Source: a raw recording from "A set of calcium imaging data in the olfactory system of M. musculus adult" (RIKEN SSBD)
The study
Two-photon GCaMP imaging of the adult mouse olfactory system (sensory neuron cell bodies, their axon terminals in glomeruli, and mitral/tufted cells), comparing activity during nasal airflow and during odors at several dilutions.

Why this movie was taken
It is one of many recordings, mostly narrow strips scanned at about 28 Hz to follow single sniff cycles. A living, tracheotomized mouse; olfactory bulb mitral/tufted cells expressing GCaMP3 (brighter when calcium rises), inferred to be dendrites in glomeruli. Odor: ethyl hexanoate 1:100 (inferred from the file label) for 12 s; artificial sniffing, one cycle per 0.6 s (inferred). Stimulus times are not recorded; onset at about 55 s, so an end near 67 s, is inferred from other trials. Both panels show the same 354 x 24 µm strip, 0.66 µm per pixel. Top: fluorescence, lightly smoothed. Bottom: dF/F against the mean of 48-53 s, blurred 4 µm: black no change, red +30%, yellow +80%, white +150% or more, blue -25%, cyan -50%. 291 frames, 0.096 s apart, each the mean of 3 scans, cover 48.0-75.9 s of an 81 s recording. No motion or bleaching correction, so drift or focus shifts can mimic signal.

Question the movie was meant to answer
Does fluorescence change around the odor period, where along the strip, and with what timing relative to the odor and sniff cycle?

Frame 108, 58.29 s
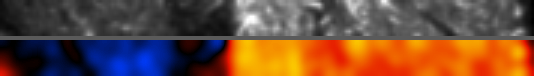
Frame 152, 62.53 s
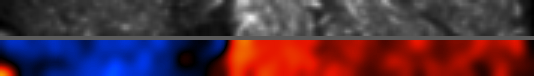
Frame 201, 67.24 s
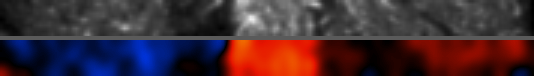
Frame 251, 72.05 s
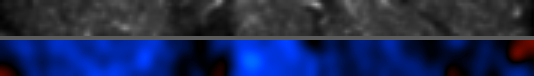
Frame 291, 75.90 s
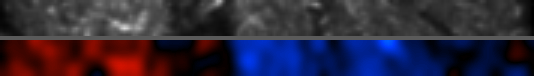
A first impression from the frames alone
The left glomerulus escapes suppression just before odor ends, is suppressed again at odor offset for about 5 s, then is released quickly near 72.3 s. Seen: the left neuropil has two separate low epochs. The first runs from about 57.6 to 65.5 s. It is interrupted by growing sniff-timed rises at 65.70, 66.28 and 66.95 s, which take it close to or above baseline. It then drops again at about 67.2-67.5 s, as the central glomerulus loses its odor response, and stays about 20% low. In the kymograph it leaves this state within roughly half a second near 72.3 s and climbs above baseline. A single inhibition lasting through the odor, bleaching or monotonic drift does not predict escape followed by renewed suppression at offset. Inference: two mechanisms may be at work, for example receptor-level block or odor-driven inhibition during odor that wears off, then a separate post-odor loss of airflow drive or network inhibition. The 5 s delay before release is unexplained.

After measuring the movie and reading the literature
Odor-silenced glomerulus partly revives, falls silent, then rebounds
In four of four trials at one imaging site, the odor-processing unit that responded first to a strong odor went quiet within about 3 seconds, regained small sniff-timed blips while the odor continued, fell flat when it stopped, and began to recover about 4.6 seconds later.

What cannot be tested comes first: there is no odor trace, sensory-axon recording, inert colour channel, other dose or other duration, so mechanism is inference. The evidence is four of four trials of one glomerulus at one imaging site.

Seen in four of four trials: the left glomerulus responds first, about 0.1 s before its central neighbour, peaks near +170%, and falls below baseline 2.4-2.8 s later. It settles at -21 to -24% while the neighbours stay excited. Small sniff-timed transients then grow to 5-8%. After the odor they stop and the patch lies flat at -24 to -29%, without sniff rhythm. It begins to climb 4.56-4.66 s after offset and ends 16-28% above baseline, while the central glomerulus is still suppressed.

Two details were overstated. The escape is mainly in the peaks: the last cycles average -9 to -14%, and at most two frames per trial exceed baseline. Release is a ramp of 10-13%/s, staggered across the patch, not a half-second step.

Was suppression imposed a second time at offset? After the last odor transient, at the lag of the preceding trough, the signal is -16 to -21%, against troughs of -18 to -20%; the difference has no consistent sign. The fall therefore starts as the ordinary decay between sniffs. One loss of drive lasting about 14 s, with recovering odor transients on top, is the simplest account. The transients lead the gap rhythm by 63-81 ms, whereas resting ones lag it, favouring odor over airflow drive. Against this, late troughs lie 5-10 points above the final floor and the floor is 3-6 points below the early-odor mean, so a weaker later inhibition is not excluded.

Could processing create it? Three-scan averaging, 4 um blur and a 5 s baseline cannot produce a repeatable sequence confined to one patch, and motion is under 0.3 um. They do affect details: offset is not subtracted, so percentages are approximate; the colour scale sharpens the apparent release; the 75.9 s cut hides the overshoot's peak; scattered light is present, as the gap brightens at onset. With one odor duration, a delay from offset cannot be separated from a delay from onset.

Saturated receptor neurons are a plausible, untested cause, predicted in PMC8369031. The nearest opened study, PMC8059884, reports strong adaptation, biphasic responses and suppression tied to reduced glutamate. What is left as new is the later sequence: partial revival, loss of rhythm, repeatable delay and overshoot. The probable source paper, Iwata 2017, could not be read and may plot these traces.

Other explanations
1. Two mechanisms (first reader): block during odor, then separate post-odor suppression. For: floor deepest after odor; central also falls to about -35% after offset, so post-odor loss of drive exists there. Against: no consistent extra drop in the first 0.3-0.5 s after the last transient, 4 of 4. 20%.
2. Lateral inhibition from central/right glomeruli as sole cause. For: suppression is present while they are active and eases as they decline. Against: left is deepest when they are no longer excited, and recovers while central is still about -30%. 8%. Slow network or centrifugal inhibition could still contribute.
3. Falling odor concentration (source depletion, then clearance), with a saturating receptor responding again as dose drops. For: central and right decline while left transients grow; overshoot after the delay. Unknown: no odor trace; adaptation predicts the same. A variant of the best explanation, not separable here.
4. Focus, motion, bleaching or scattered light as main cause. Against: drift <=0.3 um, recovery above baseline, flat neighbours, 4 of 4 repeats. For: no inert channel, left texture correlation falls to 0.77-0.87 late in odor, gap brightens at onset. Below 5%.

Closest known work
NEAREST OPENED: PMC8059884, glutamate and calcium in mouse mitral/tufted glomerular dendrites. Same: stronger odor makes steady sniff-linked input strongly adapting; biphasic excitation and suppression in 3.5% (26/748) of pairs; output suppression goes with reduced glutamate, attributed to sensory adaptation, receptor inhibition or lost external tufted drive. Left as new: partial revival during a 12 s odor, loss of sniff rhythm after offset, repeatable delay, overshoot; not described in passages read.
PMC8369031 (opened): review; at high concentration sensory neurons fire a few spikes and go silent, so the most sensitive glomeruli should be extremely transient, but bulb imaging mostly did not show it. Predicts the collapse, not the later sequence.
PMC4585128 (opened): 30 s odor reduces later glomerular responses for minutes, peripheral origin; test pulses, no below-baseline sequence in passages read.
PMC8474650 (opened): rare two-photon output types, on/off 28/500, off then suppression 2/500, suppressed 9/500; not this sequence.
PMC13116878 (opened): resting glomerular activity includes sensory firing and airflow drive, so below-baseline loss is plausible.
PMC7335155 (opened), PMC6597857 (opened), PMC6397952 (opened): antagonism, sniff-linked suppression, concentration-decrement responses; not this sequence in passages read.
PMC6666444 and PMC3098702: tried, not in collection.

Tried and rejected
Light bleed as cause of growing transients: central and corner amplitudes are constant or falling; constant bleed may still contribute to the small early-odor modulation and to phase. Focus/motion/bleaching as main cause. Full escape above baseline. Step-like release. Inconclusive: post-release sniff phase as a test of residual odor, -10 to -101 ms at 74-75.9 s. Timing to offset rather than onset cannot be decided at one odor duration. Trial 15 has a weaker late growth (peak -4.9%) and shallower floor, and its 65-90 px strip (43-59 um) barely deepens after odor (-16 to -17%). Baseline left amplitude in a check is too low for movies 12 and 13 (1.9, 2.9%, null about 2%) because the window includes odor onset; a check gives 4-6%.

